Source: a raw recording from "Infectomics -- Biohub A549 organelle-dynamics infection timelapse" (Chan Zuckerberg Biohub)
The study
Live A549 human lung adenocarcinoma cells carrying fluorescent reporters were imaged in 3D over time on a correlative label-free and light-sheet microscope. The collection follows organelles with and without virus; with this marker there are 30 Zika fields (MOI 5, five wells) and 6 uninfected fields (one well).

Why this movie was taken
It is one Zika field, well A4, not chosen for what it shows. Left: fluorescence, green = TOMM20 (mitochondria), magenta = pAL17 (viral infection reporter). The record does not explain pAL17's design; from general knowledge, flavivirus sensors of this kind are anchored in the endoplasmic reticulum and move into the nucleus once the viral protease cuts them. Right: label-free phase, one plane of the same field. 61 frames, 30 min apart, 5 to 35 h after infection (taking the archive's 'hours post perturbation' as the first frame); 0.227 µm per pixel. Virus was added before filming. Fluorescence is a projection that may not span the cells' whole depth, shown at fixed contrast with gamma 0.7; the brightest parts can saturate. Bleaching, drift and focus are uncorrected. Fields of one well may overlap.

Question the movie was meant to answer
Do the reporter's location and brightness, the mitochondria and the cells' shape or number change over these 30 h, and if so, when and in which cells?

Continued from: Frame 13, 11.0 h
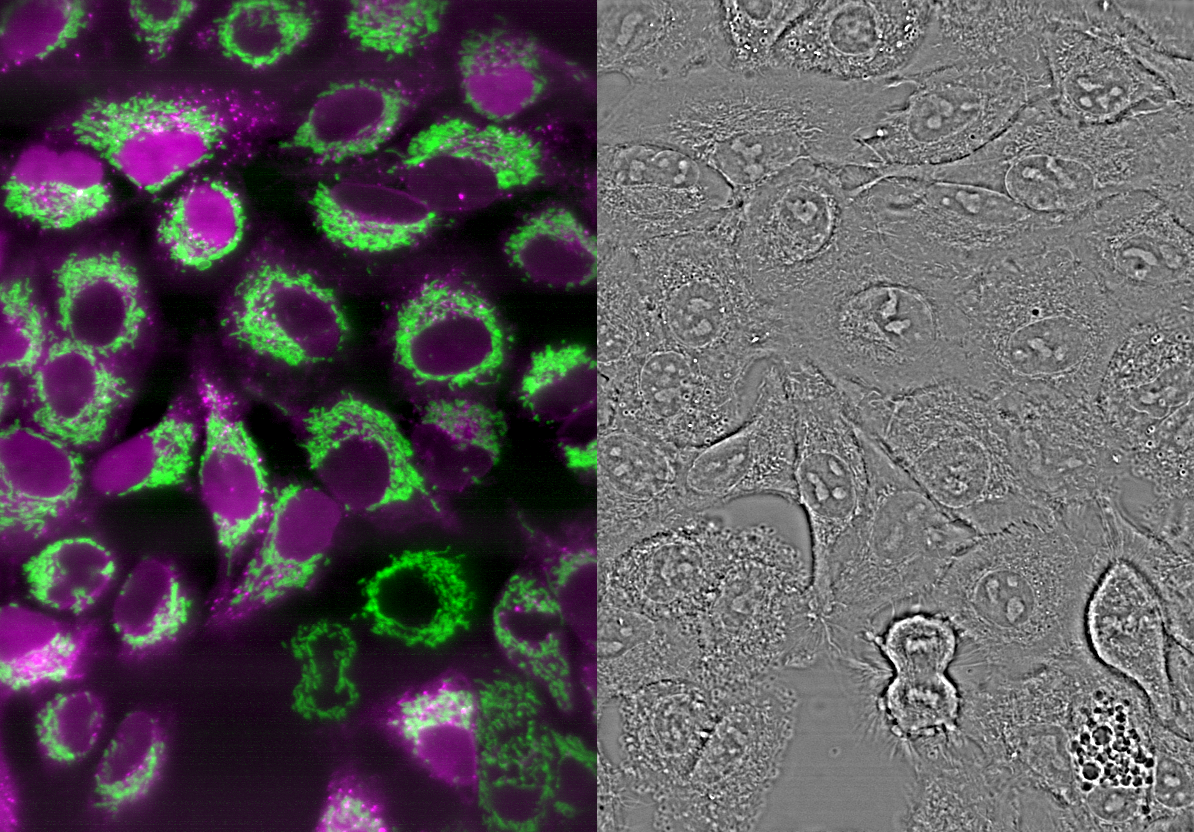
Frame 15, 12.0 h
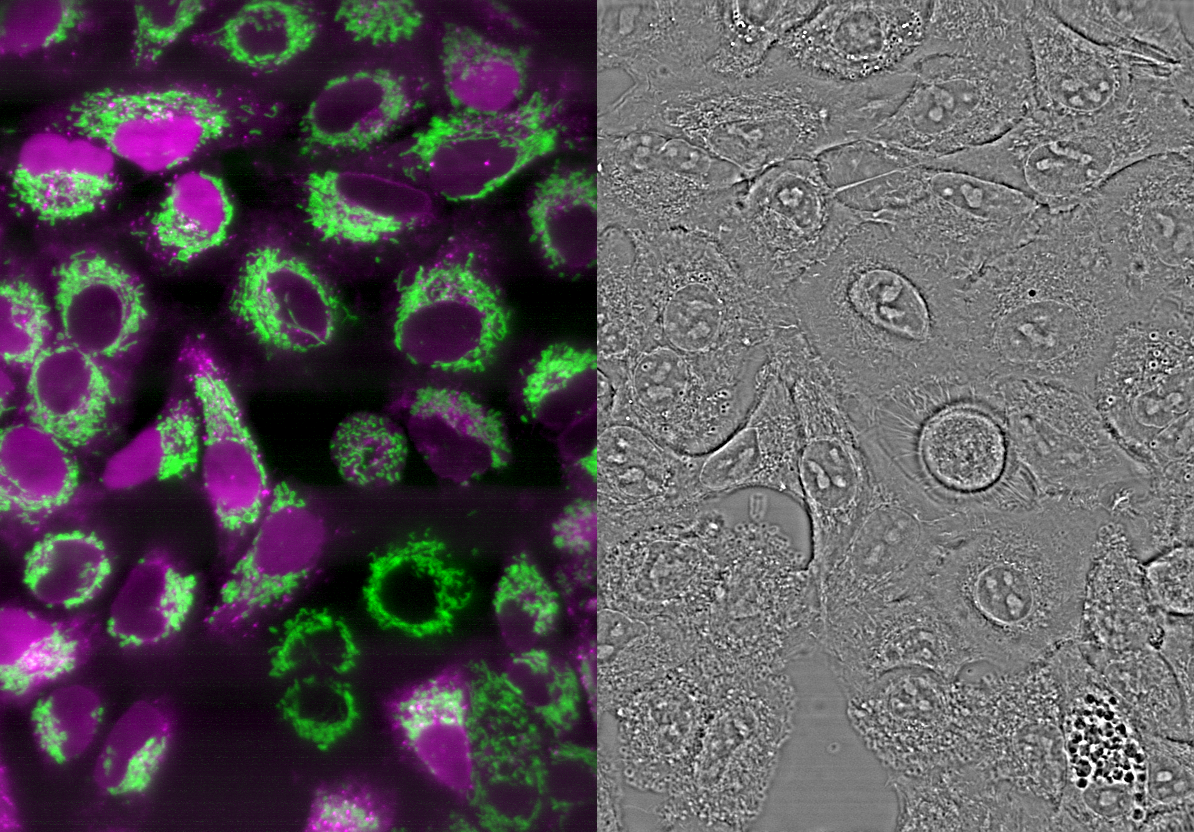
Mitosis continues in at least three cells while reporter release grows more likely in a few others. The spread cell below the centre contracts by 11.5 h, its smooth nucleus giving way to an uneven core; by 12.0 h it is a sphere held by radial retraction fibres. Its mitochondria, threads an hour earlier, are now short pieces scattered throughout. Mitotic kinases are known to drive Drp1-dependent fission, which helps daughters share mitochondria, so this fragmentation is probably mitotic rather than viral.

The furrowed pAL17-poor cell has produced two respreading daughters with mitochondrial rings around still-dark nuclei; neither can report infection. The lower-right cell also divided by 11.5 h, confirming mitosis, and its daughters are flattening.

The upper-left cluster's three nuclei brighten further, by roughly a fifth to two fifths within the hour, consistent with continuing cleavage. A nucleus at the lower-left edge rises about as much, though bright cytoplasm beside it could contribute. In the row below the cluster, a long narrow cell and its shorter left-hand neighbour, different from the upper-left pair, have moderately bright nuclei but narrow bodies, so thickness could explain them. In the central cell, a mitochondrial thread crosses a more compact nucleus, perhaps in a surface groove.

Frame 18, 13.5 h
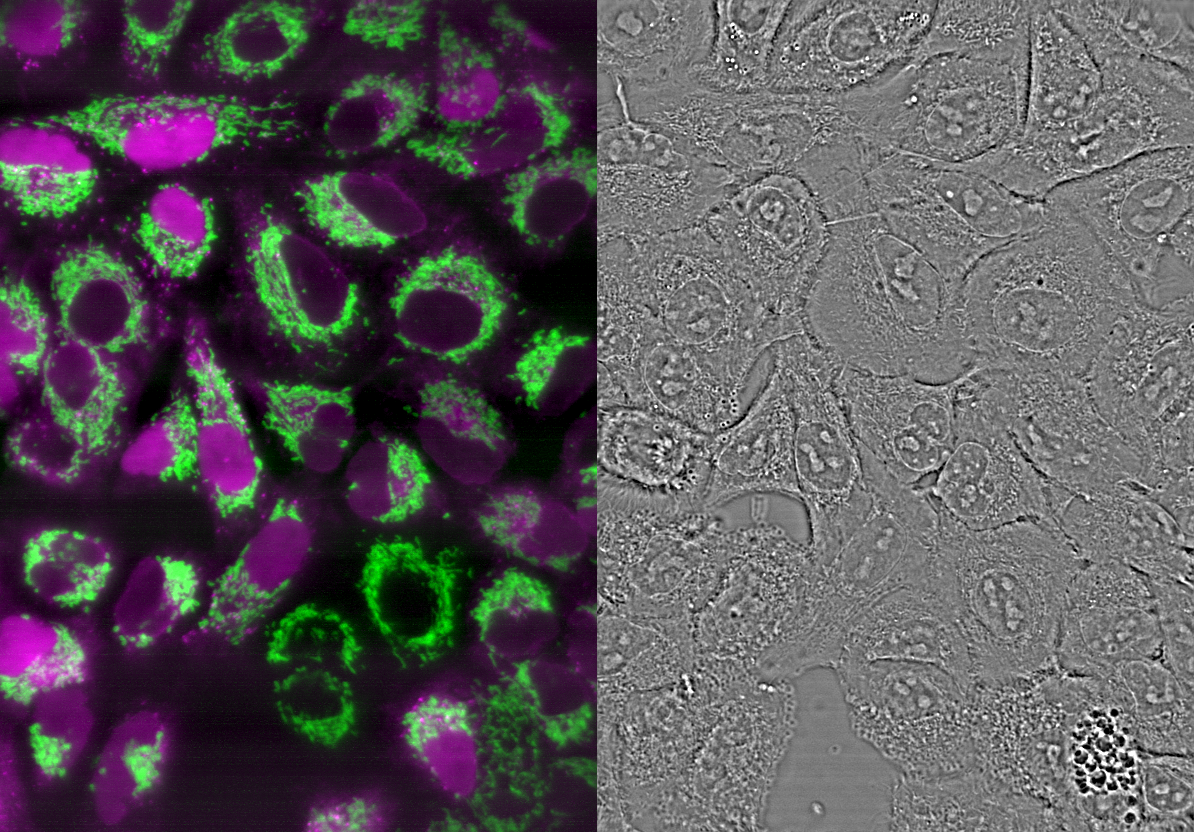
Mitosis and mitochondrial rebuilding dominate, while likely reporter release gains another cell. The sphere below the centre had divided by 12.5 h. Its daughters already contained some longer mitochondrial threads, and by 13.5 h they are spread, with dense networks beside smooth, modestly pAL17-positive nuclei. Such quick recovery supports mitotic rather than viral fragmentation.

A left-edge cell with a fairly bright nucleus at 12.5 h loses that smooth signal by 13.0 h, leaving a dark, irregular core among sparse mitochondria. It is now refractile with coarse contents in phase, so nuclear envelope breakdown at mitotic entry is likely; death remains possible until it divides or respreads.

The upper-left cluster keeps its bright nuclei, still favouring cleavage. The lower-left edge nucleus is now about as bright, half again its level at 11 h, while the cell stays spread, so the same reading is likely there. The two narrow cells in the row below the cluster change little. In the central cell, the thread left the nucleus by 12.5 h, arguing against a lasting groove; mitochondria now run in parallel bundles along one side, probably on microtubules. The pAL17-poor cells remain dark.

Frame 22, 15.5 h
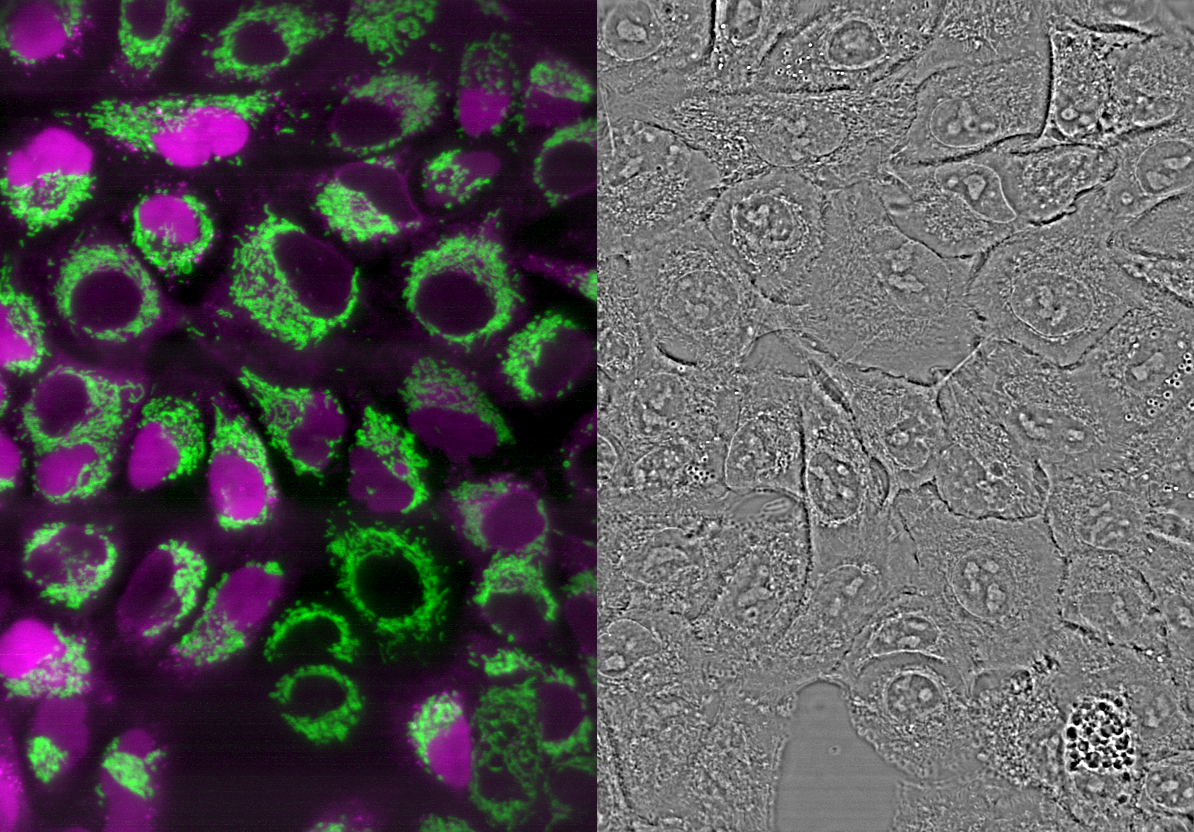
Another mitosis finishes and the left-edge one probably does, while likely reporter release spreads to more cells. The upper-right cell contracts at 14.0 h, forms two round bodies by 14.5 h and respreads as daughters, each with mitochondria around a modestly pAL17-positive nucleus. Its TOMM20 signal nearly vanished while it was round, probably because it rose out of the projected depth. The left-edge cell is no longer refractile by 14.0 h, and a smooth nucleus with surrounding mitochondria re-forms, which argues against death; its probable sister is cut off by the field edge.

A different left-edge nucleus, below the cluster, brightens by about two fifths in two hours, and the lower-left edge nucleus becomes one of the brightest in the field. Both fit further protease release. The upper-left cluster keeps its bright nuclei, and the upper-left neighbour's has become lobed. In other cells, flaviviruses gather ER into perinuclear replication compartments (PMC10754076), which could press on the nucleus, but ordinary mechanical deformation is equally possible here.

The long narrow cell below the cluster retracts its process, compacting mitochondria above its nucleus, so its slightly brighter pAL17 could still reflect thickness. The central cell's bundles spread into a broad network, showing reorganisation rather than fragmentation.

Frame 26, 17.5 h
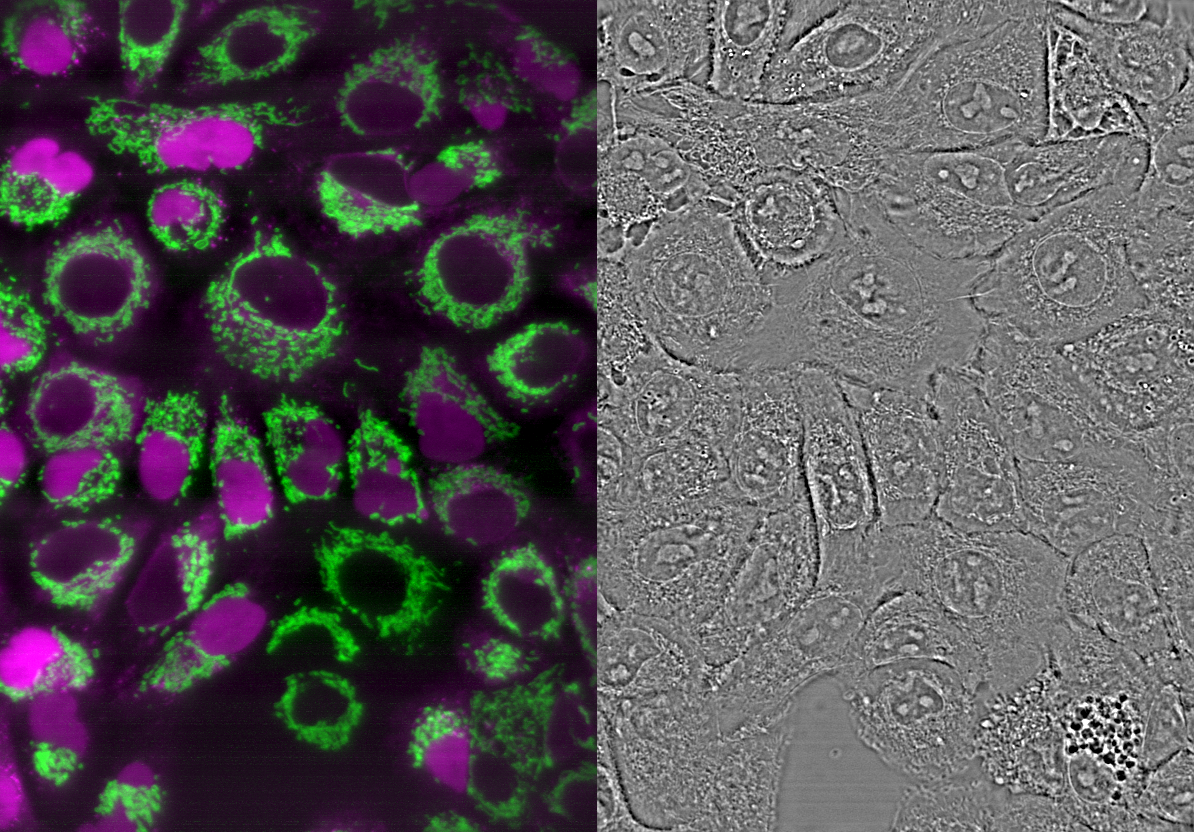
Shape change now overtakes division: I see no clear mitosis in these two hours, while the reporter-bright upper-left cells contract. The compact candidate becomes rounder and more refractile by 17.5 h. Its mitochondria tighten around the nucleus, with a few curled or ring-like forms from 17.0 h. The bright nucleus of the cluster's left-edge member becomes deeply lobed beside a packed mitochondrial mass, and its margin looks vesicular in phase. This may be virus-induced ER remodelling or stress, but actomyosin contraction could also do it. The compact cell still has a smooth, bright nucleus, which argues against mitotic entry so far.

The upper-right angular cell also shrinks, leaving sparse TOMM20 and a small pAL17 patch. It is probably detaching or rising out of the projected depth, and death is possible.

Reporter release probably continues to spread: the lower-left edge nucleus now saturates the display, the left-edge nucleus below the cluster brightens further, and an oval lower-left cell begins a slow nuclear rise while staying spread. In the central cell, mitochondria spread around the nucleus, with more separate short rods than before. Some fission is likely, though thinner cytoplasm would also resolve them better.

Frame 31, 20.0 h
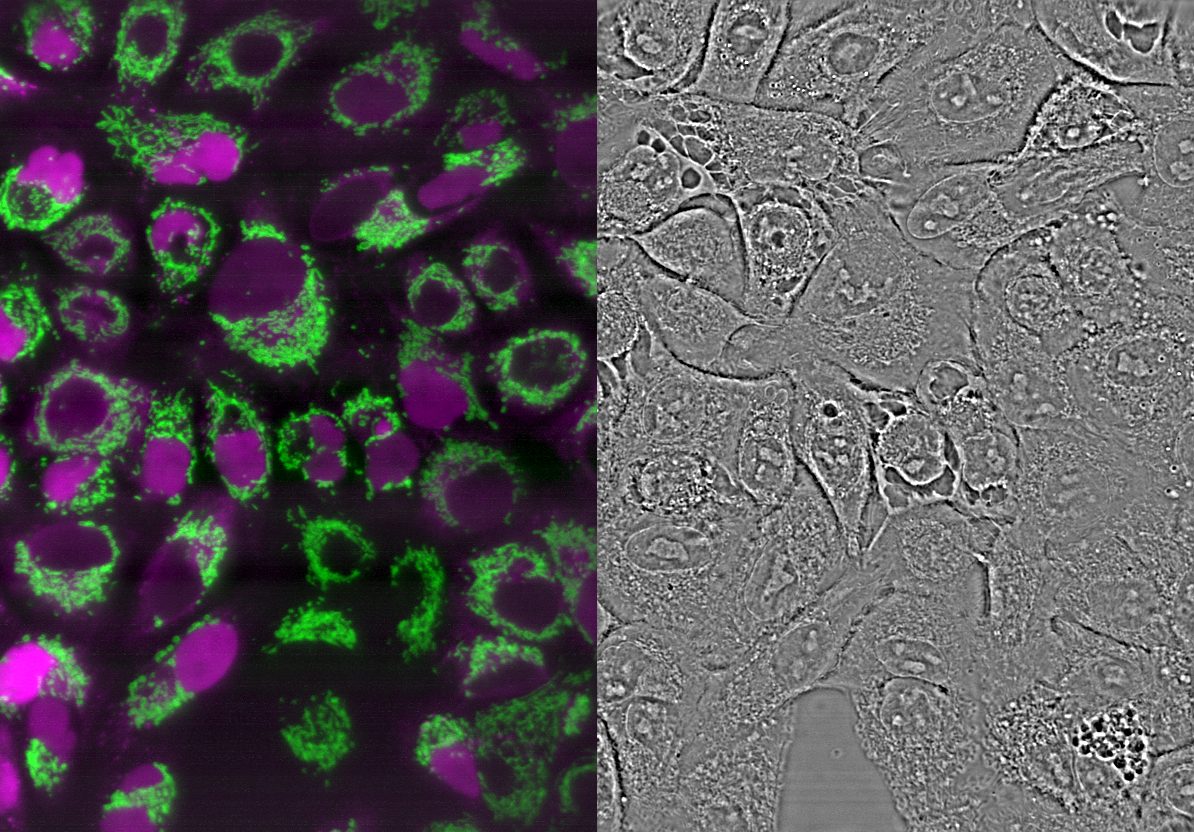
A probable cytopathic response now joins continuing division. Two neighbouring cells of the row below the central cell, the daughters of the cell that divided near 12.5 h, change together: their nuclei, carrying moderate, fairly steady pAL17, pinch into lobes from about 18.0 h. Their mitochondria shift toward short pieces and small rings, and by 19.5 h the cells are contracted, with large vacuoles at their margins. Similar vacuoles swell beside two reporter-bright left-edge cells, the one in the cluster and the one below it. In other cells, Zika is known to induce ER-derived vacuoles that precede a paraptosis-like death (PMC6971992), and uninfected fields show no such vacuolated cells by this time, so infection is likely; stress-induced blebbing or contraction remains possible. The bright upper-left nuclei stay bright and become more dented.

Three other cells divide normally by 20.0 h: one on the left, one right of the central cell, and one pAL17-poor cell, which showed a plate-like core and retraction fibres at 19.5 h. All three pairs re-form mitochondrial rings or arcs.

The upper-right angular cell regains a clear nucleus with surrounding mitochondria, making death less likely than I suggested. In the central cell, mitochondria collect on one side of its slightly brighter nucleus, which is not yet convincing cleavage.

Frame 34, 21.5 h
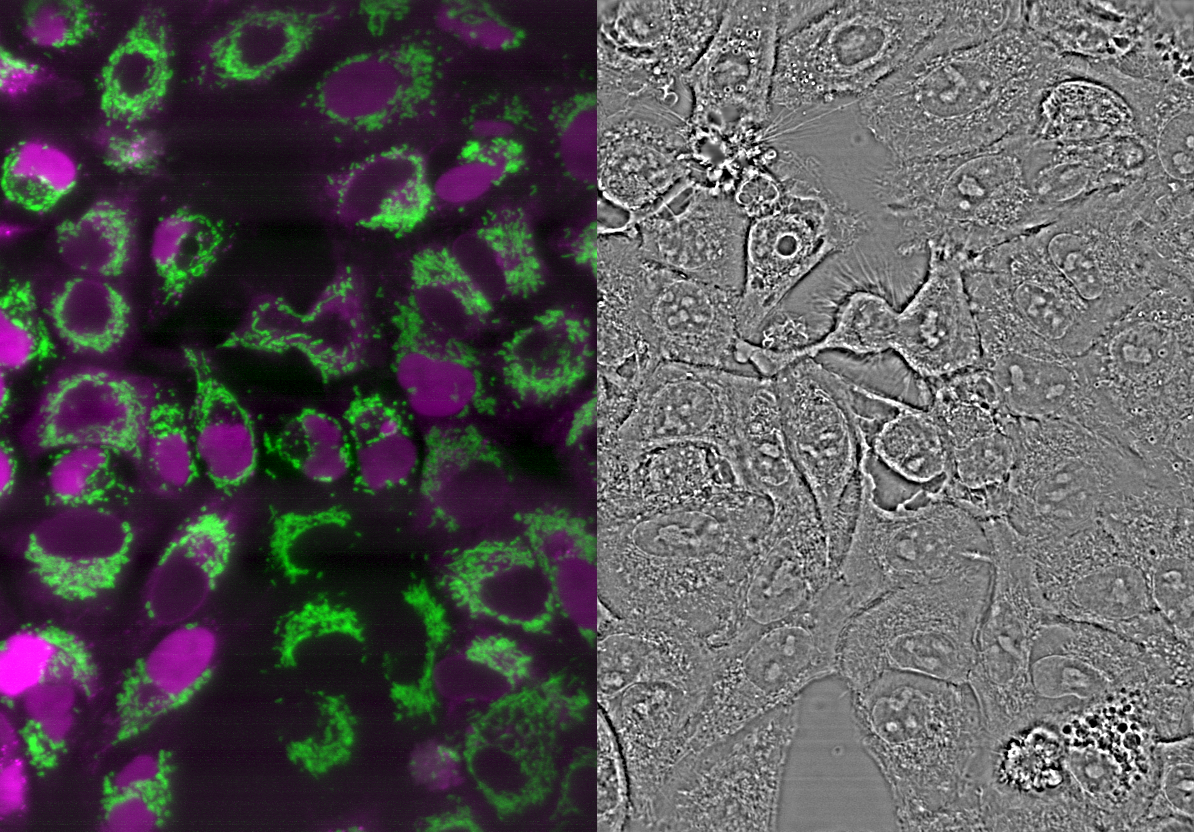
Two reporter-bearing cells now collapse and probably die, the strongest sign yet of a cytopathic effect. The upper-left neighbour, with its long-bright nucleus, contracts from 20.5 h, leaves retraction fibres on bare substrate, and by 21.5 h is a blebbed remnant with blurred TOMM20 and pAL17. Beside the heavily vacuolated cell at lower right, another pAL17-positive cell blebs by 21.0 h and loses both its mitochondrial pattern and most of its nuclear signal, as expected when membranes fail. Lifting out of the projected depth may add to the loss in both. Viral death is likely in the first; the second could be unrelated.

The central cell probably divides. Its nuclear pAL17 disperses by 21.0 h as short mitochondrial rods spread across the former nucleus, fitting envelope breakdown; by 21.5 h two lobes share a narrow neck. Contraction remains possible until they separate.

In the compact candidate, a large vacuole presses the bright nucleus into a crescent. The vacuolated pair survives, and the pAL17-poor cells keep orderly mitochondrial arcs.

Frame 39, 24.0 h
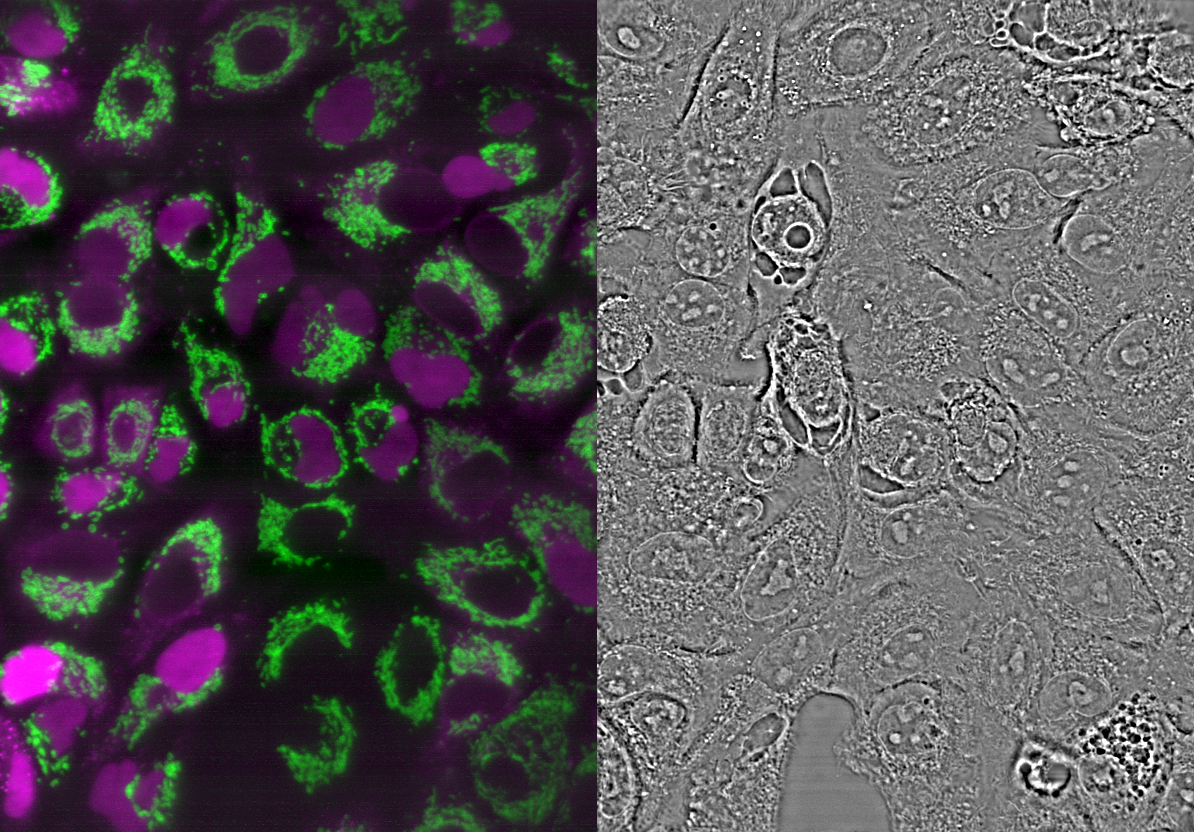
Division and probable cytopathic damage now run side by side in neighbouring cells. The central cell's division is confirmed: by 22.0 h it has two daughters with separate mitochondrial networks, which spread into much of the bare substrate above them. One daughter's pAL17-marked nucleus stays smooth, while the other's becomes multilobed around a mitochondrial mass. Faulty chromosome segregation is plausible, though virus-induced nuclear deformation could look similar. On the left, a cell with a weak reporter haze rounds by 23.5 h and divides by 24.0 h.

The compact candidate survives but rounds up, gaining marginal vacuoles while the large vacuole still dents its bright nucleus. A narrow pAL17-positive cell below it also contracts and vacuolates from about 22.5 h, and the upper-right angular cell does likewise. Both collapsed cells lose their remaining signal, supporting death over simple lifting.

The oval lower-left cell's nucleus has brightened gradually to about twice its level at 15 h while the cell kept its mitochondria and attachment, so slow reporter release is likely there. Beside it, the lower-left edge nucleus remains the brightest in the field. The pAL17-poor cells keep orderly mitochondria.

